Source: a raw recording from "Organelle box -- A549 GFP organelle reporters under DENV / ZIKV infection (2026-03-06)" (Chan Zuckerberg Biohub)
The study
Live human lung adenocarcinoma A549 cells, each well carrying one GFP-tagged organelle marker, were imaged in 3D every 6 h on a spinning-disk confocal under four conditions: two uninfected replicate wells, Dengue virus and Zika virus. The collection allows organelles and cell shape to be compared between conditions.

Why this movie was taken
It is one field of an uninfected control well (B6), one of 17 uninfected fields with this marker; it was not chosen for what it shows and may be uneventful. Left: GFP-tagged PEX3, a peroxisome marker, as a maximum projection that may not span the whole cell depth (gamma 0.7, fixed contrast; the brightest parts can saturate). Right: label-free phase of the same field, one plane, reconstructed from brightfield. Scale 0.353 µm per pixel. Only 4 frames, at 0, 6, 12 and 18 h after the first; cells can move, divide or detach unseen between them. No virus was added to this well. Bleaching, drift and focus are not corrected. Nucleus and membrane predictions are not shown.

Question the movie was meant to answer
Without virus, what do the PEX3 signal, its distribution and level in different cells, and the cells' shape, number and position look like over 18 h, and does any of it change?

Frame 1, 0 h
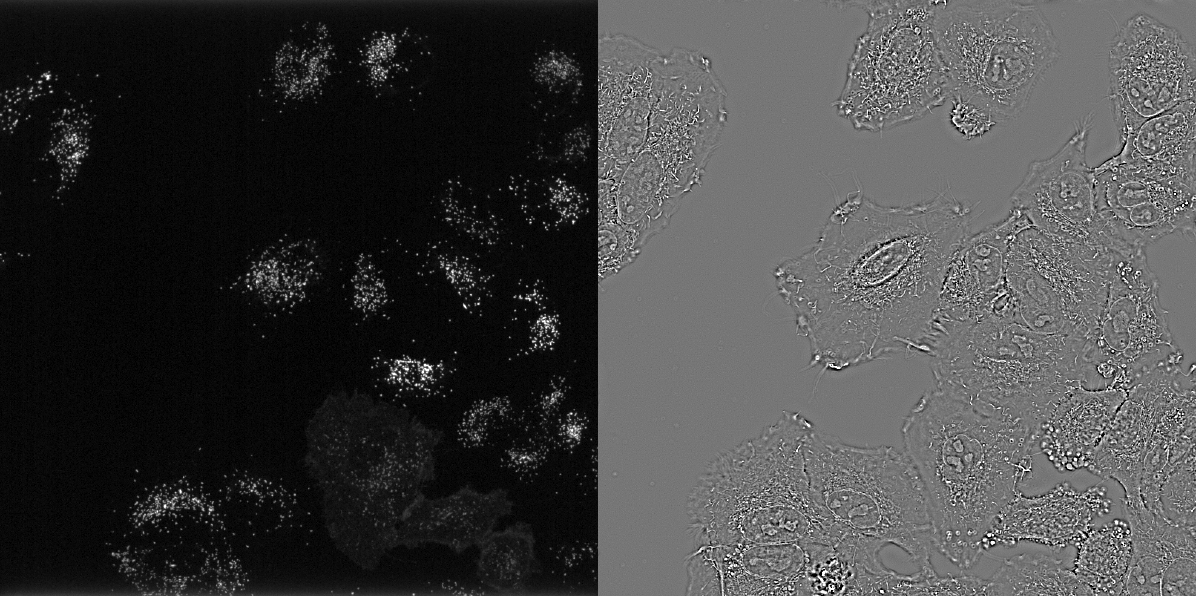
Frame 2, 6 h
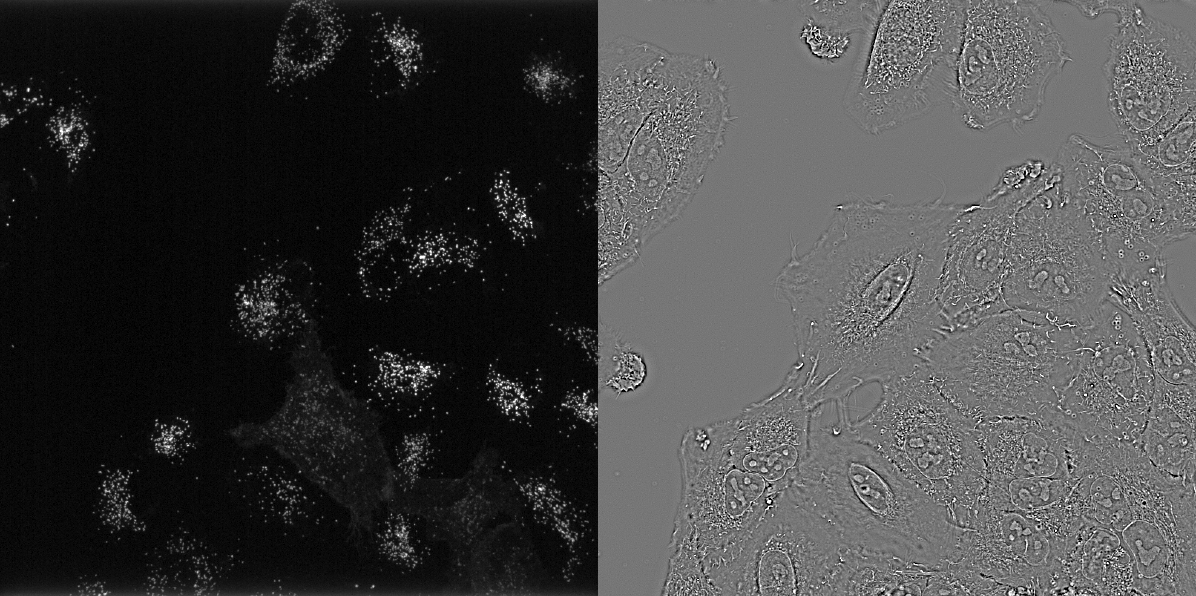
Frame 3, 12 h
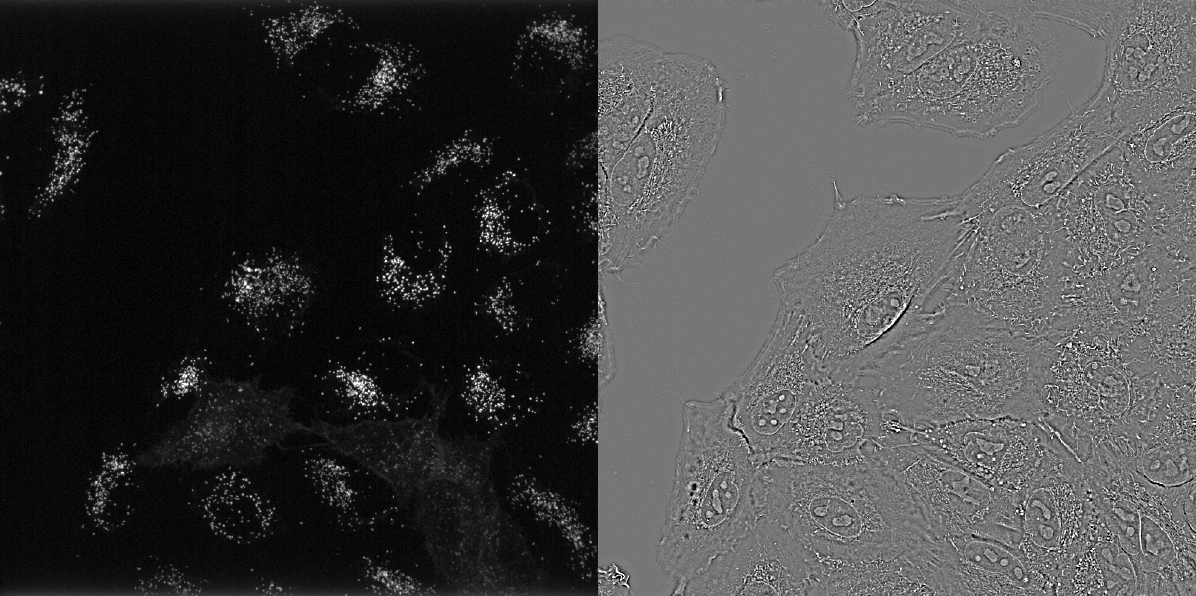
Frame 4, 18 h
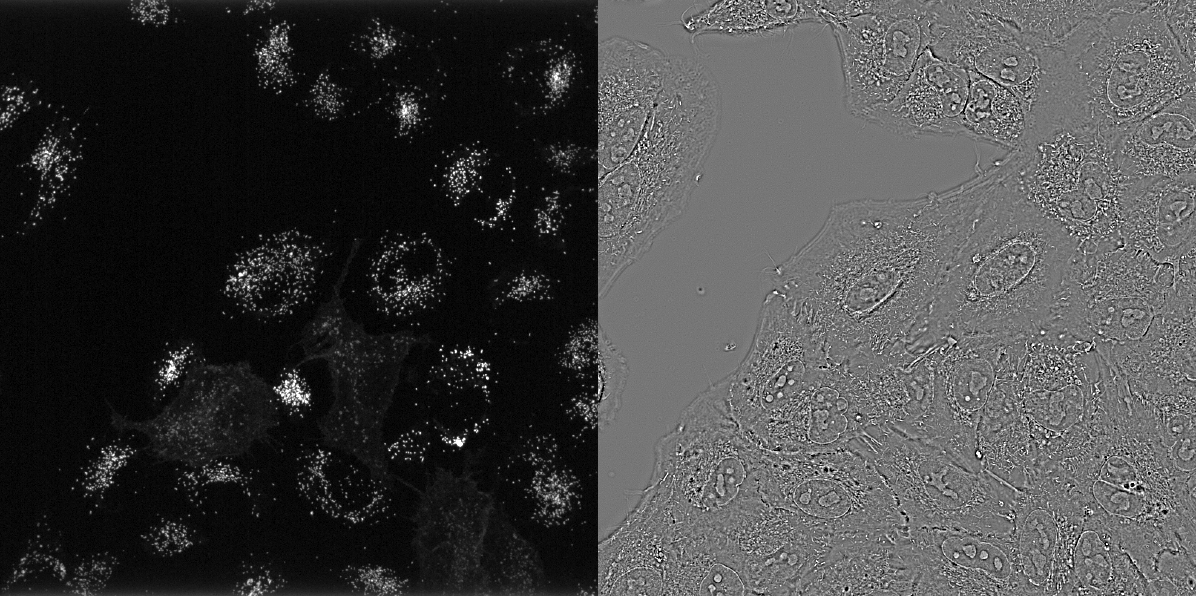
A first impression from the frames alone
A minority of cells keeps PEX3-GFP as a whole-cell haze with dim puncta for 18 h. Frames: a few cells show a diffuse GFP signal well above that of neighbouring cells, with weak puncta. The state persists through large changes in shape. It is all-or-none, with no clear intermediates and no switching to or from the punctate state. Established: PEX3 is a membrane protein whose targeting needs the peroxisome import machinery, and a failure there can send it to other membranes. Inference: candidates are a targeting defect or low mature peroxisome content, free GFP cleaved from the tag, a truncated or off-target insertion, or cells of another GFP line carried into the well. The cause matters because such cells would distort well-level comparisons with infected wells.

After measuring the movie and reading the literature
A few cells glow all over, not in peroxisomes
In a dish where the green tag should mark peroxisomes, one group of three to four neighbouring cells glows over its whole outline, fine threads included, at every time over 18 hours; stray or wrongly tagged cells are a likelier cause than a change in peroxisomes, but this was not tested.

What these cells carry could not be tested: there is no membrane or second peroxisome marker, no ATP1B3 movie, no z-stack and no genotype. What follows separates what is seen from what is inferred.

PEX3 sits in the peroxisome membrane, and most cells here show bright perinuclear puncta on a dark body. One contiguous group low in the field differs: GFP outlines each whole cell, with sparser, dimmer puncta. It has 3 cells at 0 and 6 h and 4 at 18 h, beside 20-33 punctate clusters.

The observation holds. Median haze is 22.0-23.6 at all four times, against 3.0-3.6 around punctate clusters and about 1 on empty ground. Neighbours are in focus in the same frames and values are not saturated. A maximum projection cannot create haze in these cells alone, but it does stack surface and cytosol, so it can make a surface or cytosolic label look like an even haze. Gamma and gain raise the visibility of the haze, not its contrast with neighbours after inversion.

Closer views suggest, but do not prove, a surface label: filopodia, tails, ruffles and bright seams. Counts are mixed. GFP is clearly low over 2 of 4 nuclei and unremarkable over 2; it is brighter over none. Of 73 fibre detections, 65 have at least half the body's brightness but only 11 match it, and there is no excess over control at 0 h, about 2-3x later. The interior is brighter than the edge at 6-18 h. Cytosolic GFP is thus unlikely rather than excluded.

The pattern is rare. In 0 of 5 other fields, one of them the same well, is there a whole-cell hazy cell; the detector that finds over 21,000 px per main frame finds 0 px in 17 of 20 frames and at most 2013 px in the rest. Dim reticular or punctate cells do occur there, so 'no clear intermediates' is too strong. Persistence is of the group; cells were not followed between frames.

The nearest paper opened, PMC4172262, found surplus or undeliverable PEX3-GFP on mitochondria, and ER-directed PEX3 on ER. An outline label is not what it describes. A simpler inference is a different tagged protein: stray cells of another line (about 50%; the set includes ATP1B3-GFP, a check, a subunit of a plasma-membrane pump) or an aberrant insertion in the PEX3 stock (about 28%). No print report of the movie was found. This is a quality-control flag: such cells should be counted and set aside before wells are compared.

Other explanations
1. Off-target or truncated tag insertion in a PEX3-stock cell, about 28%. For: the same pixel evidence, and the dim puncta if they are peroxisomes; random integration is a known problem in knock-in pools. Against: nothing decisive; the record does not say how the line was made. Untested: junction genotype.
2. PEX3-GFP mistargeting or few peroxisomes, about 9%. For: dimmer, sparser puncta. Against: known off-peroxisome PEX3-GFP goes to mitochondria, or to the ER when ER-directed, and the haze does not look reticular. Untested: PEX14 or catalase stain.
3. Free or cleaved GFP in cytosol, about 10%. For: 2 of 4 nuclei indistinguishable from cytoplasm, interior brighter than edge at 6-18 h, most fibres dimmer than the body. Against: free GFP should enter all nuclei, and 2 of 4 are clearly dimmer; seams and filopodia are bright. Untested: immunoblot.
4. Focus, depth, display or stress, about 3%. For: projection may not span the cell. Against: sharp filopodia and in-focus neighbours in the same frames; intact spread cells in phase.

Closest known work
Nearest, PMC4172262 (opened, keyword passages): PEX3-GFP is mainly peroxisomal in human cells, mitochondrial in high expressers and early in PEX3-deficient cells; ER-directed PEX3-GFP reaches ER at high level. Same: a minority with off-peroxisome PEX3-GFP. Differs: transient expression; internal organelles, not a whole-outline label. Left as new: only that one A549 group shows this outline pattern, likely a line-purity matter.
PMC12346671 (opened): random integration gives false-positive cells in knock-in pools; other gene.
PMC11037917 (opened): randomly integrated split-tag fragment gives uneven expression; not mislocalisation.
PMC11254989 (opened): Na,K-ATPase at plasma membrane and endosomes; bears on the candidate only.
PMC5064655 (opened): PEX3 inserts in ER; the search words brought up only the reference list, so it is uninformative on plasma membrane.
PMC11217276 (opening only): PEX3 affects ITGB3 at the plasma membrane, not PEX3's own location.

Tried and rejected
- First haze mask also caught dense puncta; replaced by one excluding bright-spot density, which finds the visible hazy cells.
- My earlier claim that thin fibres are as bright as the body rested on one fibre (about 50 units). Counted, only 11 of 73 reach it; claim withdrawn.
- Earlier claim that nuclei are dimmer narrowed to 2 of 4.
- Edge against interior does not separate membrane from cytosol and leans the other way at 6-18 h.
- One seam profile was badly placed and uninformative.
- Whole-cell haze in other fields: candidates viewed and rejected.
- Searches on cross-contamination and subpopulation mislocalisation gave nothing closer.

